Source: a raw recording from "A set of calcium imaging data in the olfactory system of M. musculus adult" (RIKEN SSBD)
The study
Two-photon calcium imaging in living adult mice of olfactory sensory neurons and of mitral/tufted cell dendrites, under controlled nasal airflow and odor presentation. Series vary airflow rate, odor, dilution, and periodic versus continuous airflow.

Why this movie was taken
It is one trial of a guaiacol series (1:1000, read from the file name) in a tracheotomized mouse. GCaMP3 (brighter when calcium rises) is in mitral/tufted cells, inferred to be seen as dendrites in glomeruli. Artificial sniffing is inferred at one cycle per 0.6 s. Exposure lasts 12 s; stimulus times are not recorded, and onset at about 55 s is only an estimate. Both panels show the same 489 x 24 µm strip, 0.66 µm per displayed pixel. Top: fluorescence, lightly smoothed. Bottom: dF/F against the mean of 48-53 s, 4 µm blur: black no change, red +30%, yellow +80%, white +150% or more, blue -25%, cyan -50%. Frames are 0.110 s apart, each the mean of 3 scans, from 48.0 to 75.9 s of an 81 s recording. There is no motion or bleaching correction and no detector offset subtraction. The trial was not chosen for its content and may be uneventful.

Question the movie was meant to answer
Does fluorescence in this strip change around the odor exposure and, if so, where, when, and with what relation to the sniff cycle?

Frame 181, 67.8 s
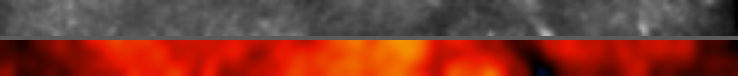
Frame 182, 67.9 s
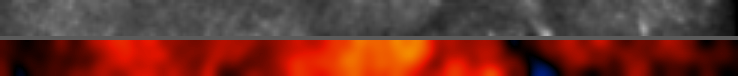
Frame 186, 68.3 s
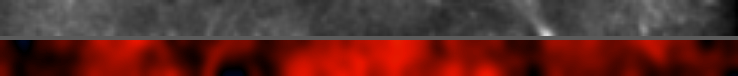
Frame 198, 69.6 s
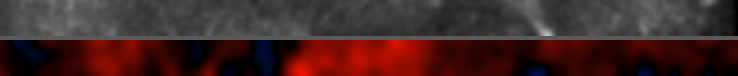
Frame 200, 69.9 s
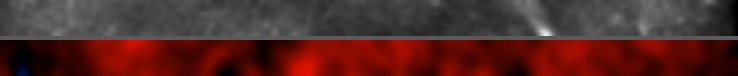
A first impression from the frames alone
One glomerulus-sized territory becomes the most active as its driven neighbours lose their odor drive, then fires again alone. Seen: the gap climbs to about 48% at 67.8 s while the left neuropil, the patch and the tufts beyond the process collapse. It falls to about 26% at 68.3 s and returns to about 40% at 68.7 s, sharply bounded and mostly alone. The two peaks are about 0.9 s apart, not one sniff (0.6 s). Established: some juxtaglomerular neurons respond to odor offset, and mitral/tufted cells can be released from inhibition. Inference: an odor-offset or disinhibition response confined to one glomerular unit, possibly delayed by a slow circuit path. Light from neighbours cannot explain it because they are in decline or trough.

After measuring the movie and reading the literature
One glomerulus peaks as the odor ends
When a long odor pulse ended in one trial in one mouse, and the neighbouring patches of the smell-processing layer fell quiet, a single patch about 70 µm wide brightened, dipped and flared again within a second; this resembles a known but uncommon "odor-off" response, but one trial cannot show that the odor's end caused it.

What could not be done comes first: one trial, one odor offset, no valve record, no other movie. Cause is therefore untested.

Most of the strip behaves as expected of mitral/tufted dendrites: a jump at 55.4 s, waves at the 0.60 s sniff period, and collapse about 12 s later. One territory of five compared does something else. The gap at about 210-285 µm goes from 30% at 66.6 s to 47% at 67.8 s, dips to 26% and returns to 39% at 68.7 s, when left neuropil, patch and tufts are at 9-18%. The first reader's numbers are right.

It is real. Predicting each of 27 overlapping boxes from distant ones, 5 exceed +0.20 after offset, all in this territory; the other 22 reach 0.14 at most. Contrast is 0.16-0.19, against at most 0.078 in 64 pre-odor frames. Lateral shifts could change it by 3%; axial motion was not tested. Averaging and blur cannot make it, and the gray panel agrees. The pixels vary together within sharp borders, so a glomerulus is a natural inference, though only a 24 µm slice is visible.

Several results narrow the story. Raw fluorescence was slightly higher at 59.1 s, in the odor (51%); "most active" is true because neighbours fell. Of local events with prominence at least 0.10, none precede the odor, two occur during it and three after, only one of them at offset. The second peak is a separate event only at a lower threshold. Whether the offset peak beats odor-period bursts depends on how much neighbour light is assumed. The rise begins at 67.03-67.14 s, before the first response plus 12 s, which fits offset only if the valve led the response. An adjacent strip also stays raised.

The best explanation remains an OFF or rebound response followed by irregular bursts, now about 50%: the strongest 1.76-s window of neighbour-subtracted signal starts at 67.58 s (0.26 against 0.12 earlier and 0.16 later). Coincident or unmasked ongoing bursting has 30%, recovery of a saturated glomerulus during washout 12%. Inhibition is not shown.

OFF responses are known: 2% of 91 responding glomerular regions in mouse, verified with exposure lengths (PMC3578271), and decrement responses in mitral/tufted cells (PMC6397952). What is left is a particular time course in one trial. The source paper was not found. Repeats with valve times and two exposure lengths would decide it.

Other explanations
1. Ongoing local bursts of this territory, one strong burst coinciding with odor end, or becoming visible once neighbours dim: 30%. For: local events at 59.0, 61.97, 73.5 and 75.9 s, and a rise that begins slightly early. Against: the strongest window is at offset, and local events before odor are at most small (0 at prominence 0.10).
2. A high-affinity glomerulus blocked at full concentration that recovers during washout: 12%. For: it would peak in the falling phase. Against: no strong early transient at onset (a check plot) and little sniff locking afterwards. Not testable without sensory axon imaging.
3. Neighbour light or slow neighbour decay: below 3%. Against: neighbours at 0.10-0.36 of their odor level, core at 1.3-1.5; held-out control.
4. Lateral motion, display or normalisation: below 3%. Against: 3% at most from shifts; same course in the gray panel. Axial motion at 67.1-68.0 s is untested and somewhat more possible for the first peak; registration is steady at 68.7 s.
The remainder is unassigned. Release from inhibition, mitral rebound and juxtaglomerular OFF drive cannot be told apart here.

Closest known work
PMC3578271 (opened, passages) is nearest. Mouse bulb, in vivo two-photon: calcium rises at odor offset, shown to follow offset by varying exposure length; 3% of responding juxtaglomerular cells and 2% of 91 responding glomerular regions were OFF. Same: OFF rise in a glomerular region. Differs: not mitral/tufted-specific GCaMP3, and the passages read do not describe two peaks 0.9 s apart under fixed artificial sniffing, nor later bursts.
PMC6397952 (opened, passages). Mouse mitral/tufted cells responding to concentration decrements. Same: output cells signal a fall in odor. Differs: cells and concentration steps, not a glomerular territory.
PMC8127944 (opened, passages). Mitral/tufted glomerular imaging; counts 1 s after the plume because tufted cells can rebound after inhibition. No OFF glomerulus in the passages read.
PMC8059884 (opened, passages). Some glutamate responses return slowly after offset; calcium suppression mostly follows glutamate suppression, a caution against assuming lateral inhibition.
PMC3610170 (opened, passages). Apparent offset responses can come from sniff bursts; unlikely here because the 0.60 s sniff cycle continues.
PMC4254087 (search result only). Mitral bursts, but over >100 s.
PMC4219419, PMC11908152 (opened, no match for the offset words).
Left as new: only the particular time course, in one trial.

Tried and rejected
Neighbour light (regression, subtraction at five leak values, held-out boxes): rejected as the cause, but it decides whether the offset peak outranks odor-period bursts. Lateral motion: rejected. A steady 0.9 s rhythm: best period 0.898 s for the whole territory at amplitude 0.014, but 0.602 s for the core; not claimed. "Fires only at offset": rejected, events at 59.0, 61.97, 73.5 and 75.9 s. Suppression during odor: could not be measured. My first regression was scored on its own training data; a check replaces it, and the odor-period error rises from SD 0.05 to 0.05-0.07. First motion script failed, replaced in a check.
Data preparation: averaging 3 scans per 0.11 s frame and a 4 µm blur cannot make two peaks 0.9 s apart or a 70 µm patch, and the less processed gray panel agrees. The 48-53 s baseline sets the zero, not the dip and second peak. The excerpt ends at 75.9 s during a rise, so that last event is cut short, and the 24 µm strip shows only a slice of the territory.

